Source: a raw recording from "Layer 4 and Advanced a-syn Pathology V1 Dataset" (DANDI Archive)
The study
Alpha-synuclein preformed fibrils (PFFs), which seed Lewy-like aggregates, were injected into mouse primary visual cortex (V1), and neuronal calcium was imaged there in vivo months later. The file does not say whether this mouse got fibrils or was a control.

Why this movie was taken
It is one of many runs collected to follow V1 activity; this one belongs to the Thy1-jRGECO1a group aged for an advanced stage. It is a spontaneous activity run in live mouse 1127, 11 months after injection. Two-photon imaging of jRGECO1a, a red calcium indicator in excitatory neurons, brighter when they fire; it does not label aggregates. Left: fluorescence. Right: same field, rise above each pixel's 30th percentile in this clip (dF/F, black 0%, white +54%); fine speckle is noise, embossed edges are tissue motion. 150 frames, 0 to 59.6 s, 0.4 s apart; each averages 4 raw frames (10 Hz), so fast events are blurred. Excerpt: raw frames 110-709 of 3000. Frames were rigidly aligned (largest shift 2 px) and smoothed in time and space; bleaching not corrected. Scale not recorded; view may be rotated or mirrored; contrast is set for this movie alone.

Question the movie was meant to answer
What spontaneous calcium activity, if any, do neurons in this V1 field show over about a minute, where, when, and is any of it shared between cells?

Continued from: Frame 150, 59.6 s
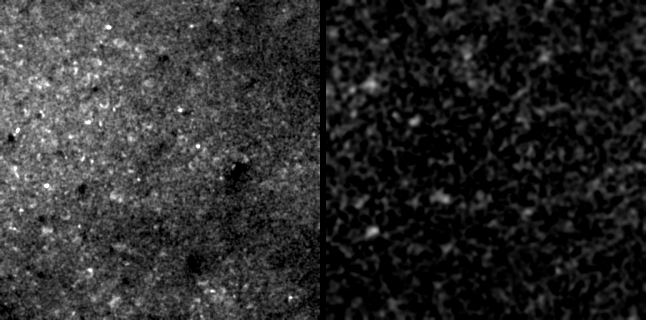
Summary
Excitatory V1 neurons report their spiking through jRGECO1a: calcium enters with spikes, then pumps clear it. Over this minute most visible cells stayed near baseline, while a minority fired separate bursts, commonly cleared within about a second. Firing passed between scattered neurons, with loose, staggered overlaps near 18-22 s and 23.6-25.2 s.

One lower indicator-rich neuron was exceptional. The same soma fired at 4.0-4.8, 20.4-24.4, 30.4-31.6, 41.2-43.6, 50.4-54.0 and 58.4-59.6 s; its long signals suggest sustained spiking. A neuron beside the upper small dark gap burst repeatedly, among others at 14.4, 17.6, 20.0, 21.6, 31.2 and 40.4 s. Two separate cells in the far, dimmer part also recurred: the dim-region soma at 16.4, 18.0-18.4 and 44.4-44.8 s, and a far-margin soma at 25.6, 28.0 and 32.8 s.

The broadest shared episode, at 41.2-42.0 s, joined separate somata and neuropil everywhere (7-15%), then broke up cell by cell. Near-silent spells came at 39.6 s and 46-50 s. Smaller neuropil lifts of 2-4%, typically about 4 s apart, swept the whole field. Most came without loss of contrast in steady puncta, so they are probably neuropil calcium; focus shifts are evident mainly near 17.6-22 s, 40 s and 55 s.

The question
Largely answered for this minute. Neurons in this field show spontaneous activity: sparse, repeated somatic bursts scattered across the plane, with the strongest, longest ones in the lower indicator-rich area (20.8, 42.8 and 50.8 s). Single-cell firing is clear at 28.4 s and 50.8 s. Sharing is usually limited to small groups for about a second, as in the local trio at 51.2 s. The exception is 41.2-42.0 s, when 28-37% of the sites that fire at other times were up, against a usual 11%, well beyond chance alignment, with a field-wide neuropil rise. Outside that event, more sites also tend to be active when neuropil is high (r about 0.5). In mouse V1, neuropil activity is known to be coherent over at least 200 micrometres and stronger under light anaesthesia (PMC5519560); brain state here is not recorded.

One minute and 0.4 s averaging prevent measuring onset order or the rate of such events. Weak sites, including most at 0.0 and 59.6 s, remain uncertain. Any effect of fibrils cannot be judged.

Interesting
1. One neuron supplies much of the strongest activity; its site is bright at 4.4, 20.8, 30.8, 42.8, 50.8 and 58.8 s, roughly every 7-16 s, each time near a neuropil crest, though other crests leave it silent. It could be a normal highly active cell or a hyperexcitable one; fibril seeding raised spontaneous activity in another cortical area (PMC8643497). Recurrence is certain, cause unknown. Compare activity distributions over the full run between fibril and control mice, and match this cell to phospho-synuclein staining afterward.

2. The shared event at 41.2-42.0 s is probably a population event: another run of this mouse has a larger one, with neuropil up about 20%. That neuron and the mid-field soma were active together here and at 20.8 s, so they may belong to a recurring ensemble, with low confidence. Test with time-shuffled correlations over all 3000 raw frames and with pupil or running records.

3. Several bright puncta keep nearly constant positions and brightness from 0.0 to 59.6 s, unlike active somata. They could be lysosomal indicator, which jRGECO1a forms in mouse V1 (PMC4846379), or lipofuscin. Their stability is clear, their identity a guess. Check emission spectra, indicator-negative aged mice, and LAMP1 and phospho-synuclein staining.

